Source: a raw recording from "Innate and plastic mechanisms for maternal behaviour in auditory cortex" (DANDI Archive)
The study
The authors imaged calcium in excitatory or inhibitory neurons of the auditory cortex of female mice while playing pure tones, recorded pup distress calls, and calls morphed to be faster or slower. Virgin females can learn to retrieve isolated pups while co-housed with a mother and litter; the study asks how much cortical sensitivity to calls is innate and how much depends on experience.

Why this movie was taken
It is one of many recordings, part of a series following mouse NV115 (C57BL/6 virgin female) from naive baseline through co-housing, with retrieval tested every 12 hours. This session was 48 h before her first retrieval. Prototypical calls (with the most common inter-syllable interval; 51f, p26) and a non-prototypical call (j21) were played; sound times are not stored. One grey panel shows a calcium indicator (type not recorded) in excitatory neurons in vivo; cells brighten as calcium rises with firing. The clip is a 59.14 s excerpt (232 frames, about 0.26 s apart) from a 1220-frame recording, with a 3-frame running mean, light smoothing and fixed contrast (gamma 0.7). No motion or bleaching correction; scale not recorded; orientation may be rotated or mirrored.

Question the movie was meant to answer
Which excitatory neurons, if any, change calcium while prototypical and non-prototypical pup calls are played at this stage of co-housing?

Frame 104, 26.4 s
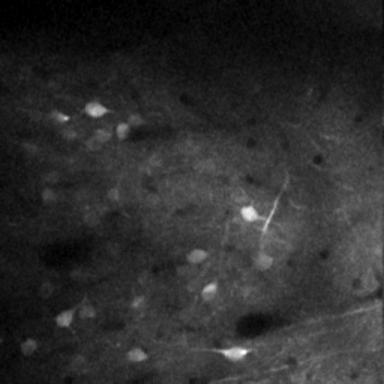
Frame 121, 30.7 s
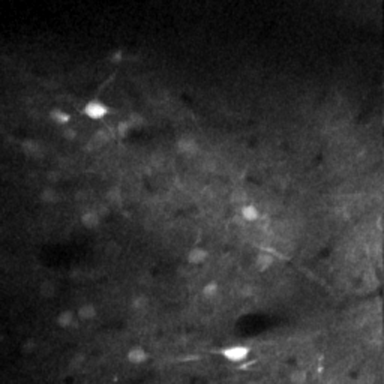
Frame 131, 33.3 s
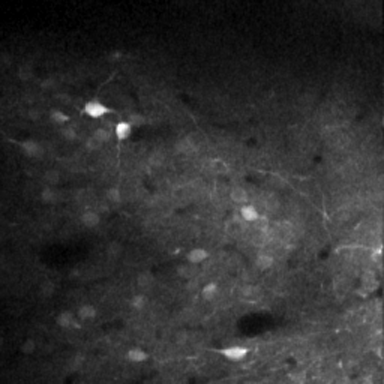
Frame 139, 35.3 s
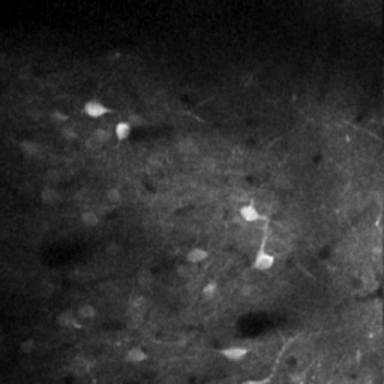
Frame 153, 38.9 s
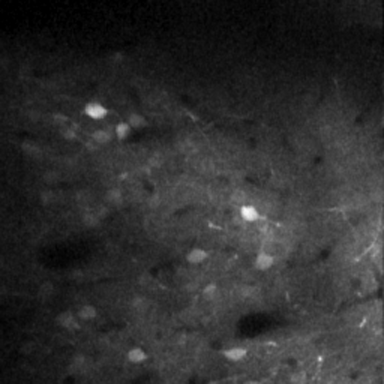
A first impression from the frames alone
Five structures brighten in a similar order twice, about 31 s apart. Seen: near 24-28 s the lower-centre neuron rises, then the central neuron (about 25 s), the straight neurite (25.3-26.9 s), the corner soma (clear at 26.4-26.9 s) and the ring-shaped soma beyond the large vessel (27.6-28.7 s). Near 54.5-59.1 s the same five rise in much the same order: lower-centre (54.5-55.8 s), central (55.8-56.3 s), straight neurite and corner soma (clear at 57.3 s), ring-shaped soma (58.4-59.1 s). The notes record most of these rises singly and do not link them. Inference: a repeated sound or a recurring spontaneous sequence could replay this order. Cautions: there are only two passes, I chose the cells after seeing them, and central activity differs greatly in size. The spindle-shaped cell joins only the first pass, and an oblique neurite near the pyramidal-shaped cell comes late in the first (30.2 s) but early in the second (55.6 s).

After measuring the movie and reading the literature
Five structures light up twice; replay unproven
Four nerve cells and one dendrite in a mouse's hearing cortex lit up in nearly the same order twice, 31 seconds apart, more neatly than most shuffled data, but the nine other structures active the first time did not return with them and a second clip of the same cells lacked the full order, so chance cannot be told from replay.

Two tests that would settle this cannot be run: aligning the events to sound times, which are not stored, and searching the remaining four-fifths of the recording.

What is seen: excitatory cells fire sparsely, each episode showing as a sharp calcium rise and slow decay. A lower-centre cell, a central cell, a straight dendrite of an unseen cell, a corner soma and a ring-shaped soma rise one after another over about 4 s near 24-28 s and again near 54.7-58.8 s. All five keep their half-rise order, with lags of 30.66 to 31.29 s. The order is softer than that sounds: the corner soma has an early step in the first pass and two second-pass onsets share a frame. Motion and repeated frames do not explain it; running averaging blurs onsets but cannot make a second pass.

Is it more than chance? Evidence for replay is stronger than I first reported. A pool of 98 structures, built without naming the five, returned exactly these five as its best match, and none of 150 shuffles did as well. A thousand shuffles of a similar pool, with the dendrite added by hand, gave 0.7%. The result is fragile, however: when the dendrite was merged with its neighbour the figure was 11.7%, and at a stricter threshold another trio won (p = 0.64). I ran ten such searches, and the first reader was free to notice any pattern.

Biology gives reasons for doubt. A repeated call should bring back other responders, yet 9 of 14 structures active in the first pass did not recur at this lag, and with the five masked the rest of the field was less alike between passes than in 99% of other window pairs. The spindle cell, very bright in the first pass, is silent in the second. Four of the five fire outside the set; only the dendrite is confined to it. In one other clip of the same cells (registered at r = 0.88), at most three of five fitted, as in 62% of shuffles. Near 32-33 s the lower, central and corner cells rise together there, but in another order and without the ring cell.

I conclude, by inference, that chance is the likeliest single explanation (about 55%), with a sound-driven subset (25%), a spontaneous motif (14%) or shared arousal (5%) open. The claim covers five structures, two passes and one clip; the cause is untested. The nearest paper I opened, PMC3689151, reports repeated few-cell sequences in hippocampal slices at millisecond precision. The source paper could not be opened.

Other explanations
1) A repeated pup call drives these five structures, about 25%. For: sounds were played; sparse call responses are plausible; blind search p about 0.01. Against: 9 of 14 co-active structures do not recur, none outside the five; onsets spread over nearly 4 s, long for one short call, though a train of calls could do it (inference); whole-field lag profile only z = 2.3 near 30.5 s, including the five, against 4.7 at 23.3 s. The deciding test, alignment to sound times, cannot be run: times are not stored. 2) A recurring spontaneous motif, about 14%. For: same statistics; motifs are reported in slices (PMC3689151). Against: 0 full matches in 59 s of the same cells; four of the five fire without the set. The deciding test, a search of all 1220 frames, cannot be run here. 3) Arousal or movement loosely synchronising cells twice, about 5%. For: neuropil bumps near 24-25, 28, 54.5 and 57 s. Against: bumps also occur at many other times. No behaviour trace is available. 4) Motion, focus or frame repetition, about 1%: against, shifts and frame differences and cells changing in opposite directions together.

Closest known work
PMC3689151 (passages opened) is the nearest: repeated multineuronal spike sequences in hippocampal CA3 ex vivo; 27,804 sequences in 9 videos, mean 3.4 neurons, about 108 ms long, repeated 2.1 times on average, above spike-swap surrogates. Same: few-cell sequences repeated about twice and tested against shuffles. Differs: slice hippocampus, 2-ms precision with an excess that falls as timing is loosened, against one 4-s sequence matched to about 1 s in vivo. PMC9534770 (passages opened): sound-evoked and ongoing assemblies differ in awake mouse auditory cortex. Same: area, in vivo two-photon imaging. Differs: 30 Hz, known sound times, many trials, about 300-ms population events, no seconds-long order. PMC6968873 (not opened, abstract): spontaneous correlated networks in mouse auditory cortex over weeks. PMC6737089 (not opened, abstract): avalanches in mouse A1. What would be left as new: a seconds-long ordered set in auditory cortex of a co-housed virgin, which is not established here.

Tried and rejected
Whole-field onset-image lag profiles for a common sound period: strongest lags differ (main 23.3 s; rec_15980706 17.4, 40 s; naive baseline 20.2 s; EV84 11.3, 17.2, 21.8 s; NV43 20.5, 45 s), so no schedule was recovered; some peaks may come from drift or one bright cell. A first event-based lag count had its main best match at frame 4, lag 190 (8 structures, 0 of 300 shuffles); several members begin at frames 4 and 197 near the right edge, it was not pursued, and later main-movie searches left out the first 22 frames. Sequence similarity over 18 frames favoured lags of 48-50 and 89-91 frames over 120. My first neurite mask missed the structure and was replaced. The oblique neurite has one clear rise in my mask, at 55.0 s, before the central cell; its 30.2 s appearance is by eye. Similarity restricted to the five footprints gave 0.221 against a null median of 0.375; single bright somata dominate it, so I draw nothing from it. The naive baseline's 4-structure repeat has p = 0.15, 0.073 and 0.04, so the shuffle may be somewhat too lenient in general, or that movie has repeats of its own. In EV84 only 8 and 4 structures entered the pool, too few to count as a negative.

